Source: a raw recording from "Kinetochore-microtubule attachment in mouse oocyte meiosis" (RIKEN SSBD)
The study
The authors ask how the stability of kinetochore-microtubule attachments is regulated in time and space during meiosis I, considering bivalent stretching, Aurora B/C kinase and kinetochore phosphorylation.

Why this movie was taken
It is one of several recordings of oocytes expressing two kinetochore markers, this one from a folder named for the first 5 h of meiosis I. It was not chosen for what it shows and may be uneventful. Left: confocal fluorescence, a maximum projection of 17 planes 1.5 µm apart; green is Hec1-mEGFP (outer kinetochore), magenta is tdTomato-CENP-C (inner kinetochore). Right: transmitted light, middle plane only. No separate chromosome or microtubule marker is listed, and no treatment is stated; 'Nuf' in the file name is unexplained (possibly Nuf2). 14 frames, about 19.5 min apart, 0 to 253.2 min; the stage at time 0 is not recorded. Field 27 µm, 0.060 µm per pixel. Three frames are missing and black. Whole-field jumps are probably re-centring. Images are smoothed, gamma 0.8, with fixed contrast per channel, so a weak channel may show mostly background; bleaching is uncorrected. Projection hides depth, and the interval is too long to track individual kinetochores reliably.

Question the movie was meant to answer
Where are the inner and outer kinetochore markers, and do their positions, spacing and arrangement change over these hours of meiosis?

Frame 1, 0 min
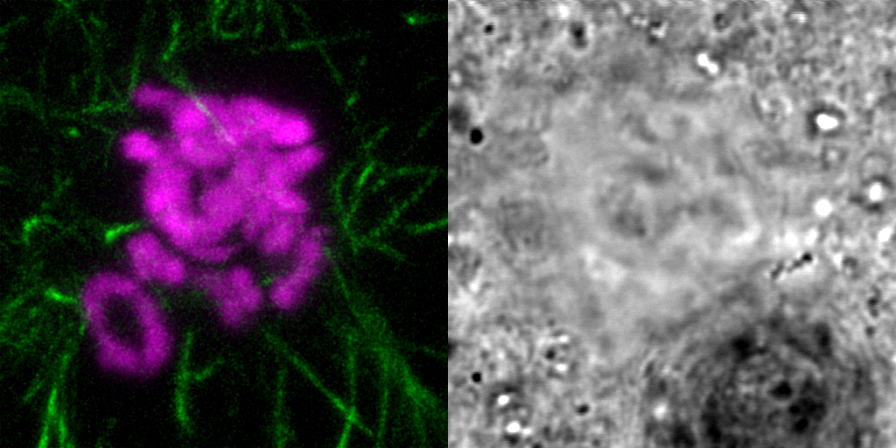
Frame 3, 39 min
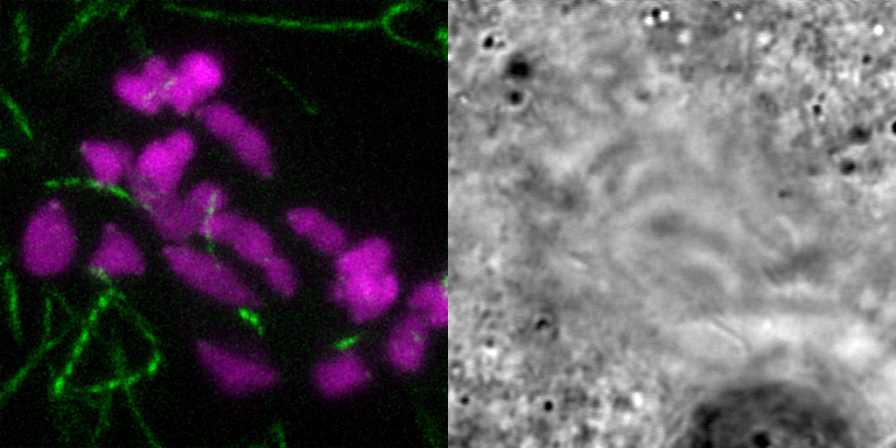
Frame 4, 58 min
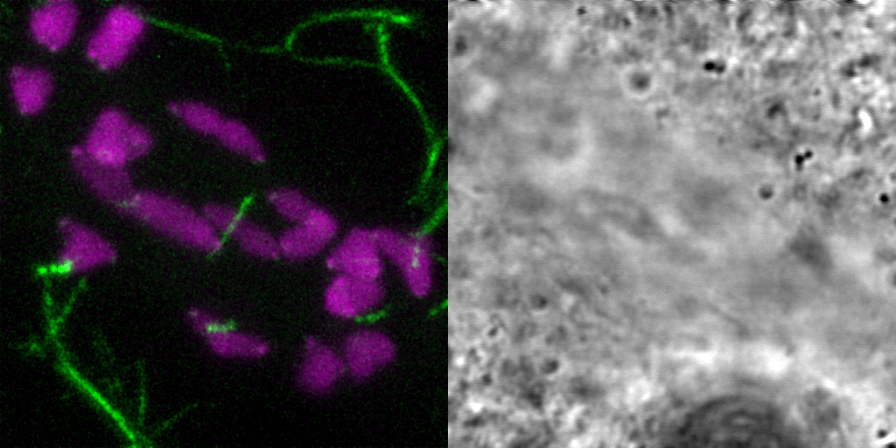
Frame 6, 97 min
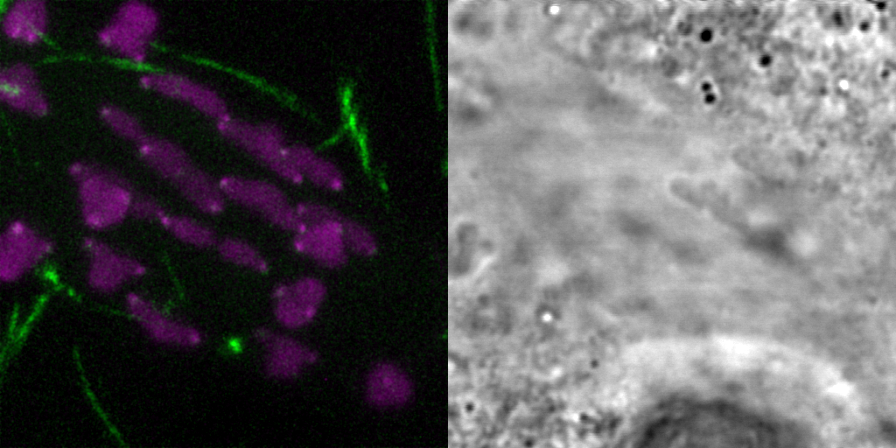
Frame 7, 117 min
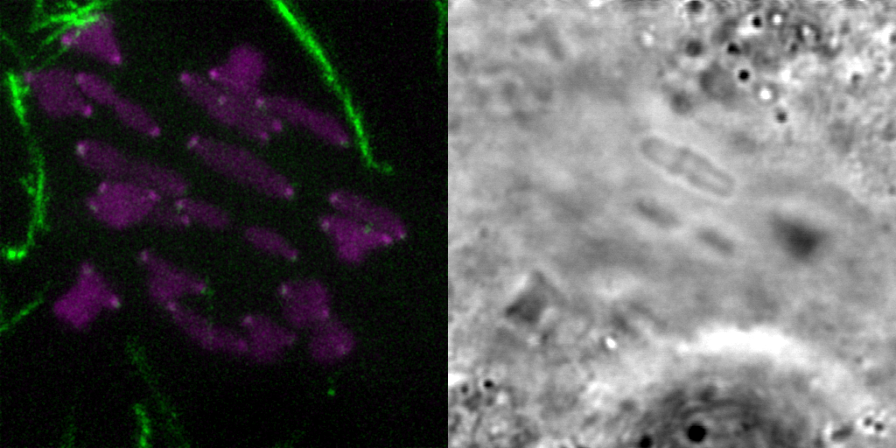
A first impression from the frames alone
Hec1 forms a cytoplasmic filament network that coarsens into a few peripheral bundles and then largely disappears. Seen: Hec1-mEGFP is brightest in many long filaments around the bivalent clump at 0 min. By 39-58 min these are fewer and thicker (an angular network, then curved and branched bundles). They mostly skirt the bivalent area until 156 min, and only fragments or one forked bundle remain at 195-253 min. Earlier measurement put visible length at over 200 µm at 0 min and about 20 µm at 214 min. Known: Hec1 normally sits at kinetochores and binds microtubules through the Ndc80 complex; sister oocytes carry these filaments already in prophase. Inference: excess Hec1, perhaps with co-expressed Nuf2, either decorates and bundles stable cytoplasmic microtubules or self-assembles, and maturation disassembles or relocates it. Decline fits a cell-cycle change in binding, for example phosphorylation of the Hec1 tail, but re-centring and bleaching contribute. Such filaments could compete for tubulin or kinetochore partners and bias an attachment study.

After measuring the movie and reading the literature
Tagged kinetochore protein on cytoplasmic filaments that dwindle
In four of four mouse eggs made to produce a tagged chromosome-attachment protein (Hec1), the protein also lay on long filaments in the imaged part of the cell that dwindled over four to five hours, and in three of the four the filaments came to point roughly at the chromosomes.

What cannot be tested comes first: no movie carries a tubulin marker, drug, dose series or uninjected control, so what the filaments are and why they go is inference.

Tagged Hec1, normally a kinetochore protein, lies on long cytoplasmic filaments in 4 of 4 early oocytes, and visible length falls from first to last frame in all four. In the main oocyte it goes from 274 um to 11 um at 214 min, with a rebound at 117-136 min and one bundle back in view at 254 min. Four thresholds agree, and shuffled noise gives nothing. Kinetochore and diffuse Hec1 do not fall meanwhile, so bleaching is not the main cause. Matched-distance density also falls, but whole-cell loss is unmeasured.

Coarsening is weaker than first claimed. Bright filament length truly grows in 2 of 4 oocytes (L23, L18); in the main one, loss of faint filaments could mimic it.

The other movies add order. In 2 of 2 oocytes caught with an intact nucleus, filaments run around it, and filament intensity drops across nuclear breakdown as kinetochores gain Hec1, with later partial recovery. Afterwards filaments become radial in 3 of 4 oocytes, beating an orientation shuffle. The main oocyte does not, in 8 of 8 frames tested, and where radial order exists the focus is only roughly the chromosomes; the field centre often fits as well.

These images are maximum projections of 17 planes. Projection cannot invent bright filaments or turn tangential ones into radial ones. It can make a shell over the nucleus look tangential at its rim and place filaments above or below the chromosomes on top of them, and it hides tilt, so lengths are underestimates. Fixed contrast hides faint filaments. The 27 um field shows part of the cell, and missing frames blur timing.

Perinuclear then aster-like order favours decorated microtubules (about 0.6). Self-assembled Hec1/Nuf2 polymers (about 0.3) remain open: loose rods persist, filaments do not join the spindle, and the main oocyte lacks order. Phosphorylation, depolymerisation, transfer and spindle clearance are all untested, as is any effect on attachment.

The readable record does not mention the filaments; the full paper and its Figure S2 were not available. The nearest opened paper, PMC3659288, already places most endogenous Hec1 outside the nucleus before breakdown and on kinetochores after. What remains new is the filament form and its reordering, most likely an expression effect and chiefly a caution for users of Hec1 reporters.

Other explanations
1. Self-assembled Hec1/Nuf2 polymers without microtubules, about 0.3. For: bright isolated rods, forks and loops, outside the spindle; the main oocyte's lack of order. Against: perinuclear then radial order, which free polymers would have to acquire from flow or another structure.
2. Actin or intermediate filaments, about 0.1. For: both are described around the mouse oocyte spindle. Against: Hec1 is a known microtubule binder. No pixel test separates these.
3. Bleaching as main cause: rejected in main.
4. Filaments merely left the field: unlikely as sole cause near the chromosomes, untested for the whole cell.
5. Noise or bleed-through: rejected (shuffle 0 um; not seen in magenta).
6. Apparent coarsening is selective loss of faint filaments: not excluded in main and L8; insufficient in L23 and L18.
7. Projection: see full report.
8. Cause of decline - tail phosphorylation, microtubule depolymerisation, transfer to kinetochores and spindle, or clearance by the spindle: none tested, none preferred.

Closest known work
Nearest: PMC3659288 (passages opened). In germinal-vesicle mouse oocytes most endogenous Hec1 lies outside the nucleus with cyclin B2 and becomes clear kinetochore puncta only after breakdown. Same: place and timing of the switch. Left as new: the filament form of tagged Hec1, its tangential order before and radial order after breakdown, and its dwindling.
PMC3030568 (passages opened): EGFP-Hec1 in HeLa gives multipolar spindles with microtubule bundles and nocodazole-resistant fibres. Differs: N-terminal tag, mitotic cells, mainly kinetochore fibres.
PMC7253481 (passages opened): RIKEN group using Ndc80-mEGFP, and Ndc80-sfGFP with Nuf2, in mouse oocytes, which makes 'Nuf' = Nuf2 plausible. Passages read mention no filaments.
PMC7054225 (passages opened): review of cooperative Ndc80 binding and tail phosphorylation; mechanism only.
PMC11503394 (passages opened): review of the oocyte cytoskeleton; not Hec1.
PMC4501430, PMC5674873, PMC12056248: abstracts only.

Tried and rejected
Width as coarsening measure: resolution-limited. Ridge length in the 5 h and MII movies: it detects kinetochores and spindle texture (250-380 um in L20 with almost no visible filaments), so visual only. Monotonic decline: rejected (L8 length 168 to 297 um between 78 and 136 min). Coarsening in main: intensity per length alone cannot show it. General radial switch: rejected, 3 of 4. Chromosomes as the unique focus: not shown; 0 to 0.30 of trial centres, and often the field centre, fit as well or better. L23 frame 4 shell distances are unreliable because the magenta hull fills the nucleus. A claim of conserved filament mass during bundling: rejected, total intensity rises in L18 and falls in others. Per-frame p values repeat the same few oocytes; the sample is 4.

